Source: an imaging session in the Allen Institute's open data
# A motor cortex neuron earns water by riding a slow network rhythm

In this mouse, a patch of motor cortex pulsed about once every 1.6 seconds. It did so before the task began, and it returned to the same tempo after each interruption by a cue or a reward. The pulses may be a normal rhythm or an epilepsy-like side effect of the mouse's transgenes. One neuron in the patch had been wired to a water spout, so that its activity pulled the spout toward the mouth. That neuron burst almost exclusively on the pulses. What differed in the task was how often it joined them: on 40% of pulses at rest, and on 85% once water was at stake.

The result was 64 rewards in 67 trials, even though the start of a trial tended to delay the neuron's next burst. It burst in long trains between trials, where bursting only delayed the next drink, and its fastest wins came from bursts already under way when the cue sounded. This session shows how a circuit can succeed at a brain-computer interface with very little control over timing.

## The circuit and the task

Excitatory neurons in layer 2/3 of primary motor cortex excite one another, receive input from thalamus and other cortical areas, and pass activity on to the deeper output layers. Making reward depend on one of them, the conditioned neuron, tests how this network gains control of a single member. In published work on this task, mice improve over tens of trials, the conditioned neuron's response roughly doubles, and most neighbours change little (Daie and colleagues, 2026, bioRxiv preprint).

Here, 22 hand-picked cells were followed 125 µm below the surface, in upper layer 2/3, in a seven-month-old, head-fixed female. Her excitatory neurons expressed the slow calcium indicator GCaMP6s. Activity is given as ΔF/F, the percentage rise in fluorescence above baseline. Four minutes of rest preceded 20 minutes of task.

On each trial the spout withdrew and a cue sounded. Whenever the conditioned neuron exceeded a fixed threshold of about 70% ΔF/F, the spout stepped forward, faster the brighter the cell. It had ten seconds to travel 6 mm, after which a lick released water. Unlike the published protocol, this one followed every trial with a period of blue-light photostimulation of random length, typically 2.2 seconds. It may have been optogenetic, but the records do not say where the light was aimed, whether it shone, or what earlier brain injections contained. From a second after the light, the next trial could start once the neuron had stayed below threshold for half a second, and the cue came about 0.8 seconds after that.

All measurements below come from this one session. The mechanisms are interpretations, and other people's results are named as such.

## 1. The whole field beats at 0.6 Hz

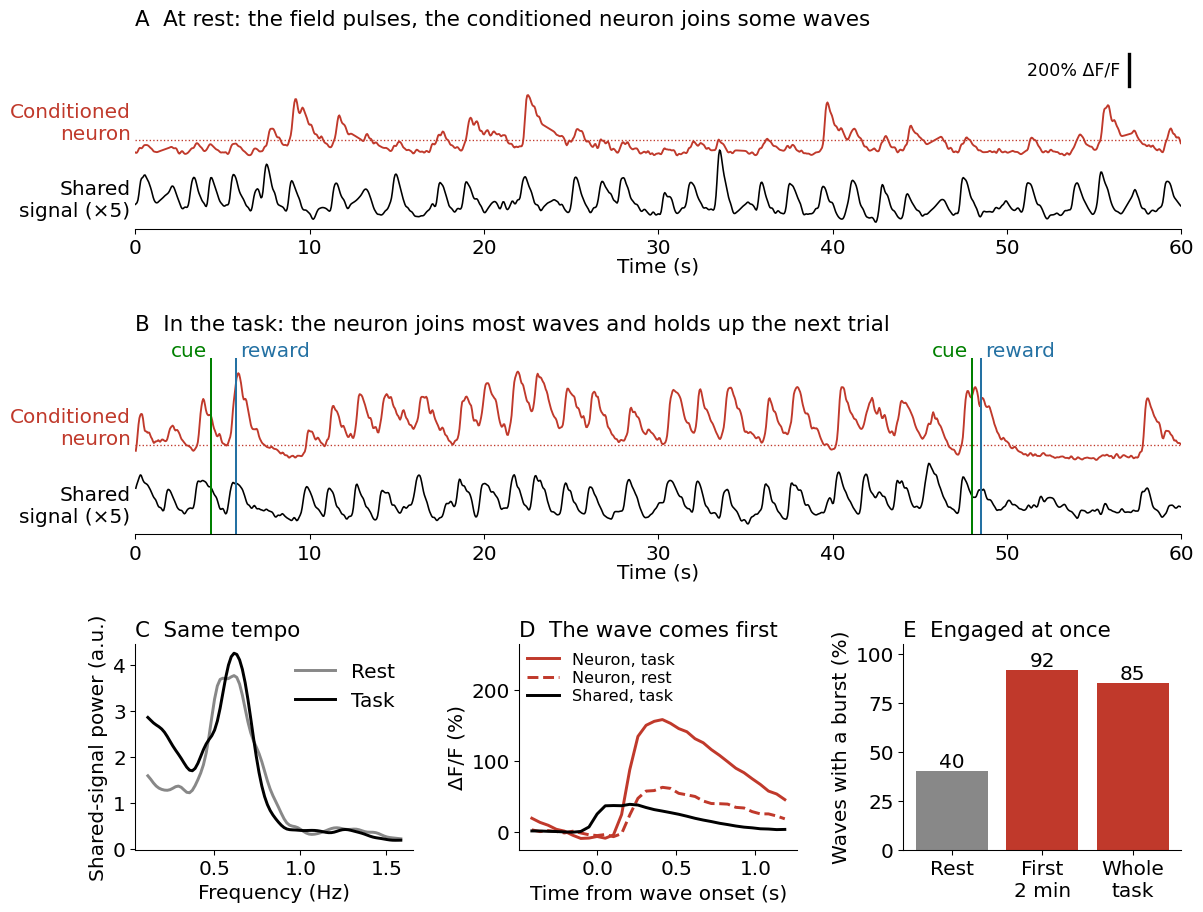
The black traces in panels A and B show the signal shared by 20 of the cells, leaving out the conditioned neuron and a partner described later. It rose in waves of about 37% ΔF/F, each lasting a little over half a second. Their frequency peaked at 0.63 Hz at rest and 0.62 Hz in the task (panel C), and stayed near 0.6 Hz in every quarter of the task. Between trials, the median interval was 1.65 seconds, with half of all intervals between 1.4 and 1.9 seconds.

The waves appeared at all 22 recording sites, yet a typical cell added a sizeable transient of its own on fewer than one wave in ten. Most of the shared signal therefore probably comes from the neuropil, the mesh of axons and dendrites around the cell bodies. The tissue as a whole is activated, while few of the sampled neurons fire strongly.

Brain movement is a poor explanation. Every site brightened, whereas a displacement should dim some. Wave size was unrelated to sideways movement (rank correlation −0.02), and the brain moved most during drinking, when waves were rare. The waves did have a link to action. Of 26 bouts of licking between trials, 21 began within 0.7 seconds after a wave's onset, against 37% expected by chance. But only 24 of the 357 waves in those periods came with a lick.

The rhythm has three plausible sources. It resembles the cortical slow oscillation, in which recurrent excitation ignites an active state and activity-dependent potassium currents help to end it. That pattern is known from sleep, anaesthesia and quiet waking (Neske, 2016, Frontiers in Neural Circuits). It could instead accompany a repeated movement of the face or forelimb, which was not measured here. Or it could be abnormal. Some mouse lines expressing GCaMP6 show epileptiform events at 0.1 to 0.5 per second, occasionally with the indicator transgene used here (Steinmetz and colleagues, 2017, eNeuro). Those events are stereotyped, are largest in and around motor cortex, and may appear mainly in neuropil. These waves fit that description. They averaged 0.44 per second in the task, rose within about 0.2 seconds and varied little in size, with half between 30 and 43% ΔF/F. Without electrical recording, that possibility stays open.

## 2. The conditioned neuron fires on the waves, and more often in the task

Of the conditioned neuron's 474 bursts in the task, 96% began on a wave, against 35% when the two records were shifted in time. At rest the figure was 98%. The neuron rose about 0.2 seconds after the shared signal in both conditions (panel D above), so it appears to follow the wave. Slower calcium build-up in a cell body may account for part of this lag.

The neuron burst on 40% of waves at rest and 85% in the task (panel E). Counting only large bursts, the figures were 16% and 59%. With the shared signal subtracted, its average rise per wave grew from 51% to 131% ΔF/F. The waves themselves were about the same size as before, and the median gain in the 20 cells that define them was just 2 percentage points.

Most of the change was there from the start. The neuron joined 92% of waves in the first two minutes, and the first 16 trials were all rewarded. Further growth was modest and uneven, from 112% per wave in the first third of the task to 144% in the last. The gain mattered more for speed than for success. Replayed through the spout's rule, the neuron's resting activity would already have won about 70% of trials, though in a median of about seven seconds.

A possible mechanism is a steady extra drive that brings this cell close to firing, so that a wave which used to fall short now sets off a burst. Entering the task may have switched on a pattern of input learned on earlier days. But the drive need not be aimed at this cell. Even at rest, it responded to waves more than twice as strongly as any other sampled cell, so a general rise in excitability could show in it first. Cues, water and the light all began together, and any of them could be the cause.

## 3. Fast trials are won before the cue

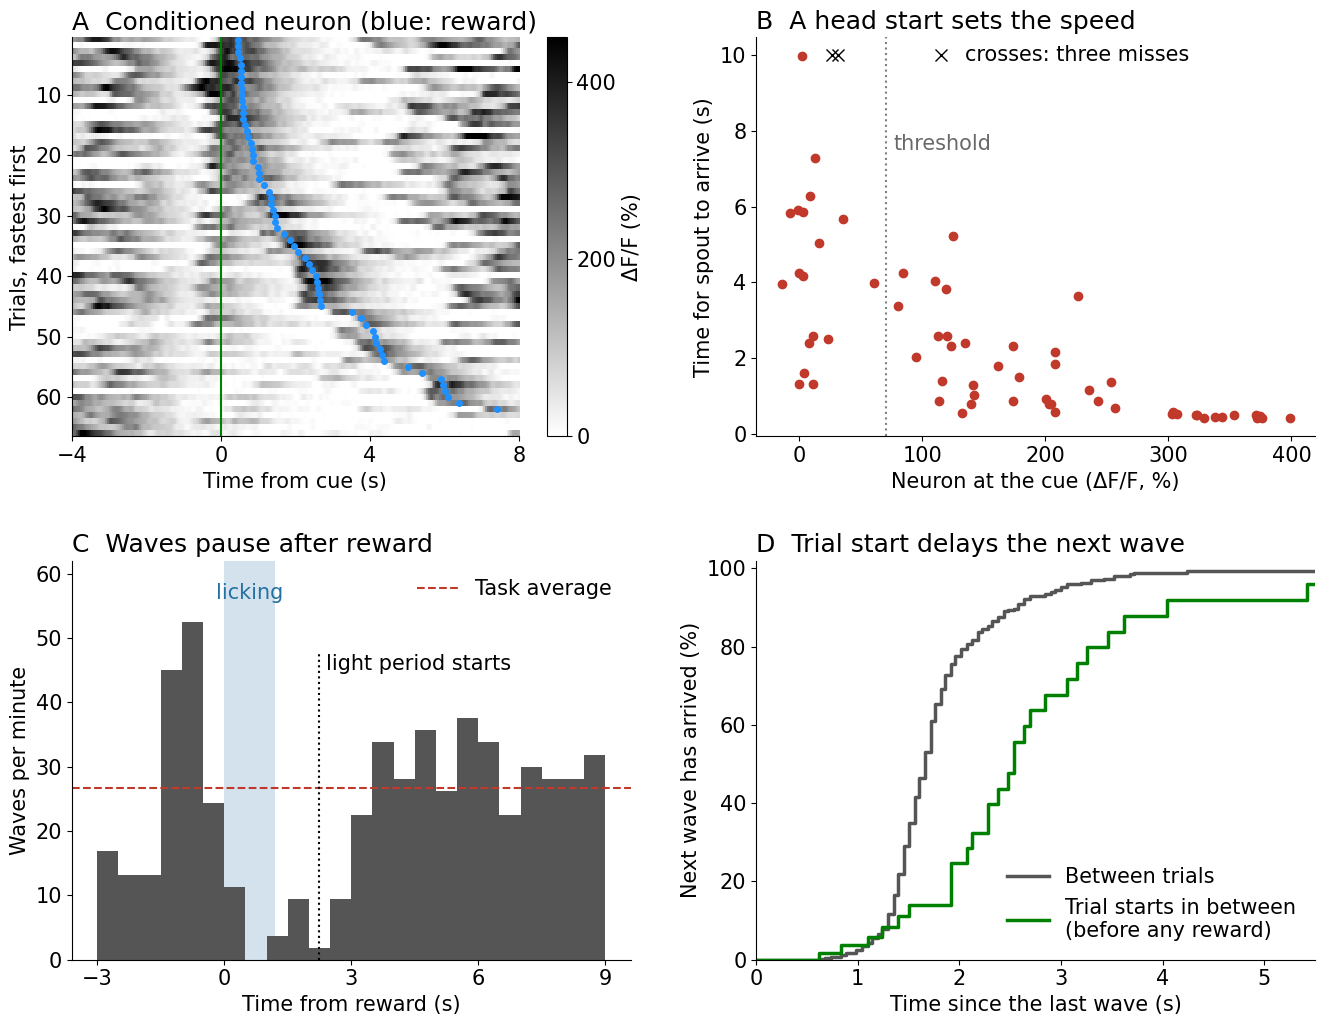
The median time from cue to water was 1.6 seconds, and 22 rewards came within one second. These look like quick reactions, but in all 22 the neuron was already above threshold when the cue sounded (panel A). In 19 of them it was above threshold before the spout had even begun to withdraw.

As the spout's rule would predict, the neuron's level at the cue largely set the speed of the trial (panel B; rank correlation −0.82). On the 46 trials when it was above threshold, the spout arrived in a median of 0.9 seconds. On the other 20 with a measurable start, it took 4.6 seconds. The cue showed no sign of recruiting a quiet neuron. When no burst had just begun, one followed within 1.25 seconds on a third of trials, compared with about half of similar quiet moments without a cue.

The rhythm and the starting rule together can explain the head start. The trial is armed when the neuron dips below threshold between waves. By the time the cue arrives, the next wave is due, and on 40 of 66 trials a fresh burst had begun in the preceding 0.85 seconds. The neuron can thus appear to anticipate the cue without predicting anything.

Trials also carried little memory of one another. Neither the previous trial's speed nor the length of the preceding wait predicted the next trial's speed (rank correlations −0.03 and −0.05).

## 4. The same bursting holds up the next reward

GCaMP6s fades slowly, so a neuron that bursts every 1.6 seconds seldom stays below threshold for half a second. The conditioned neuron therefore kept blocking the next trial. These delays added up to 524 seconds, or 43% of the task, while the trials themselves took 16%. Nineteen delays exceeded ten seconds. The longest lasted 46 seconds and contained 26 bursts.

Only 51 of the neuron's 474 bursts began during a trial. The rules exaggerate this imbalance, because bursting shortens trials and lengthens waits. Even so, the circuit showed no sign of learning to hold back. Trials did not get faster (rank correlation with trial number −0.04), and the three thirds of the task yielded 25, 19 and 20 rewards.

Daie and colleagues also found that a more active neuron lengthens the gap between trials, by about a second on average over learning. Here that side effect was the largest single use of the animal's time. One guess at why it persisted is that the feedback is lopsided. A burst during a trial brings the spout and water at once, whereas a burst during the wait produces no signal that anything has gone wrong.

## 5. Reward and the start of a trial both interrupt the rhythm

From 0.3 to 3 seconds after water delivery, waves fell to 5 per minute, against a task average of 26 (panel C above). The gap between the waves on either side of a reward was typically 4.5 seconds, so the network skipped nearly two beats. The conditioned neuron fell quiet with it. Licking ended after about 1.2 seconds, but the first wave did not return until a median of 3.7 seconds after reward.

Water was not needed to break the beat. When a trial began just after a wave, and counting only time before any reward, the next wave took a median of 2.5 seconds instead of the usual 1.65 (panel D; 55 trials). The conditioned neuron's next burst was delayed just as much, even compared with bursts of similar size between trials. The rhythm that moved the spout thus faltered just when it was needed.

Both events may rouse the cortex into a different state. Acetylcholine, which accompanies arousal, can abolish slow oscillations (reviewed by Neske), and its release could produce a pause that outlasts the licks. If the waves instead reflect a repeated movement, the mouse may simply stop moving that way when the spout withdraws and while she drinks.

The blue light cannot have started the pause after reward, because its period began 2.25 seconds after the water, and longer light periods did not lengthen the pause. It may have influenced the restart. A wave fell within 0.3 seconds of the light period's end on 29 of 67 trials, against 20 expected with shuffled durations (p about 0.01). However, the average rise began about 0.2 seconds before the logged end, so this effect is doubtful.

## 6. A second cell joins in, although it controls nothing

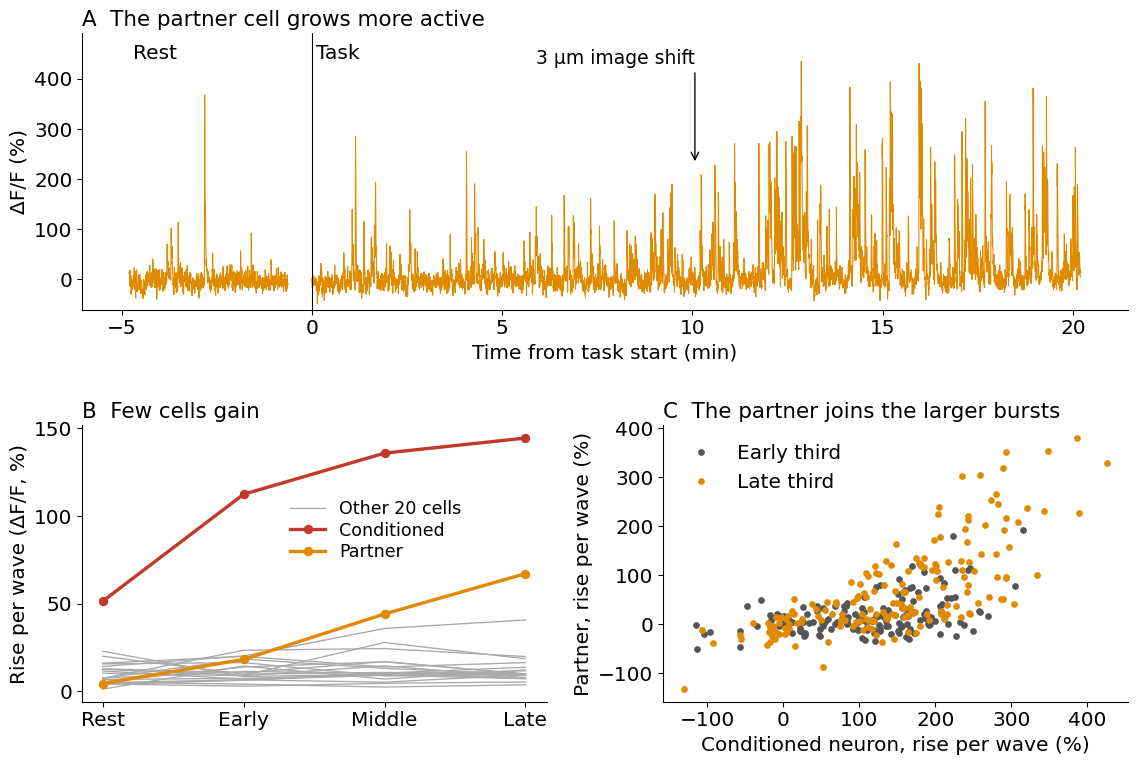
The largest growth in wave response during the task belonged to a cell with no connection to the spout. This partner gave a clear response, a rise above 50% ΔF/F, on 1% of waves at rest. In successive thirds of the task it did so on 15%, 35% and 43%. Its average rise per wave nearly quadrupled between the first and last thirds, from 18% to 67% (panels A and B). One further cell doubled its response, from 20% to 41%, and the rest changed little.

The partner's wave responses came with the conditioned neuron's on 168 of 170 occasions, where chance would give about 145, and grew steeply with the size of that neuron's burst (panel C). With the shared signal removed, their correlation climbed from 0.13 at rest to 0.42 early and 0.76 late in the task. Larger bursts in the conditioned neuron do not fully explain this. For bursts of matched, middling size, the partner's response still grew from 19% to 49%. Nor is the partner simply stray light from the conditioned neuron, since at rest it once reached 370% ΔF/F while that neuron was silent.

One caution applies. The increase was fairly abrupt, near the twelfth minute, and came about 100 seconds after the image had shifted sideways by 3 µm. A better view of the cell could have contributed. Against this, its baseline brightness changed by less than 3% across the shift, and the new position matched the one at rest, when the cell rarely responded.

The partner may share an input with the conditioned neuron and need more of it to fire. Reward could then reinforce both cells, because it cannot distinguish the one that moved the spout from one that fired at the same moment. The partner's response was three times larger on waves accompanied by licking, which hints that this input is related to movement. Its growth persisted when those waves were left out.

## 7. Other small groups carry the events of the trial

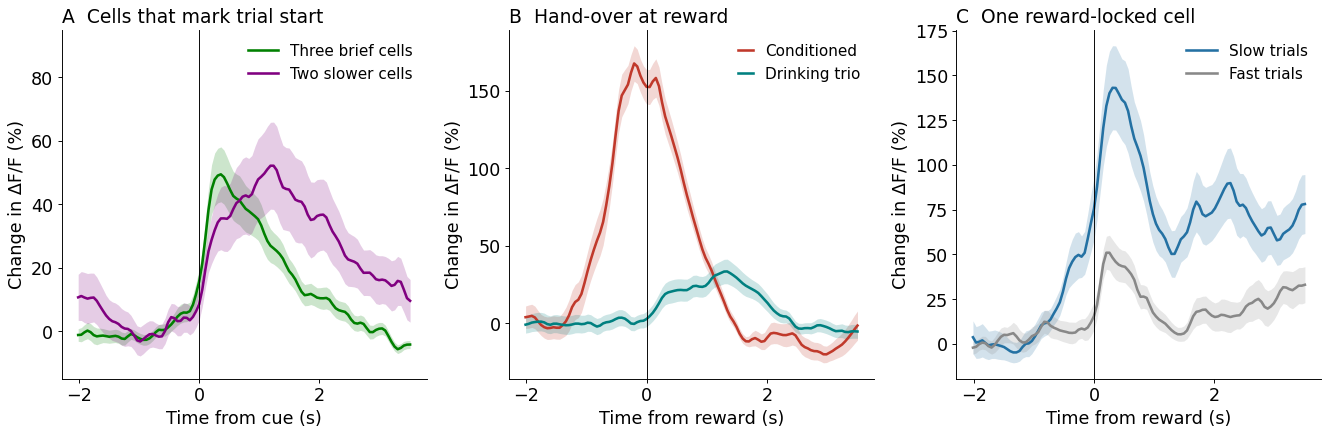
The start of a trial did excite five other cells, even on slow trials with no early reward (panel A). Three peaked about 0.35 seconds after the cue, and two rose more slowly to a joint peak at 1.2 seconds. Each responded on only about a third of trials, and none significantly predicted how fast the spout would arrive or reflected the length of the preceding wait. Two of them rose again at reward. They could be responding to the sound, the moving spout or a movement these provoke.

After reward, as the conditioned neuron fell silent, a trio of cells became active on about half of trials, peaking together at 1.3 seconds as licking ended (panel B). Brain movement could account for about half of this rise, so the trio may reflect movement more than water. Another cell peaked 0.3 seconds after reward. It averaged 136% ΔF/F when the spout had taken more than 1.5 seconds to arrive, but only 45% on faster trials (panel C; 32 trials each, p = 0.0005, the clearest of eight cells compared). Lick counts and the conditioned neuron's activity were alike in the two cases. This cell, which is also the one that doubled its wave response, began rising before the water on slow trials. It may signal an approach the mouse has had time to notice, or it may be briefly suppressed by the start of a trial.

Beneath the common rhythm, shared activity was sparse and strong. Removing the shared signal left the median pair of cells uncorrelated, as such a subtraction tends to, but 8 of 231 pairs had correlations above 0.4, where time-shifted records rarely produced any above 0.23. They formed the drinking trio and five separate pairs. The trio's members correlated at 0.51 to 0.84 in the task and at 0.27 to 0.54 at rest, so their grouping predates the day's first reward. Shared inputs or mutual connections could bind such groups, although two sites on the same neuron cannot be ruled out for every pair.

## What the session suggests

In this patch of cortex, the timing and the strength of the conditioned neuron's activity seem to have separate causes. A network rhythm that was present before the task set when the neuron burst, and cues and rewards interrupted that rhythm. Something that arrived with the task set how strongly the neuron answered, and one or two other cells joined it later. The stronger bursts turned an already winnable task into a 96% success rate, while the cue excited different neurons altogether. Whether other mice solve the task this way depends on what the rhythm is, which would take electrical recording and movement tracking to settle.

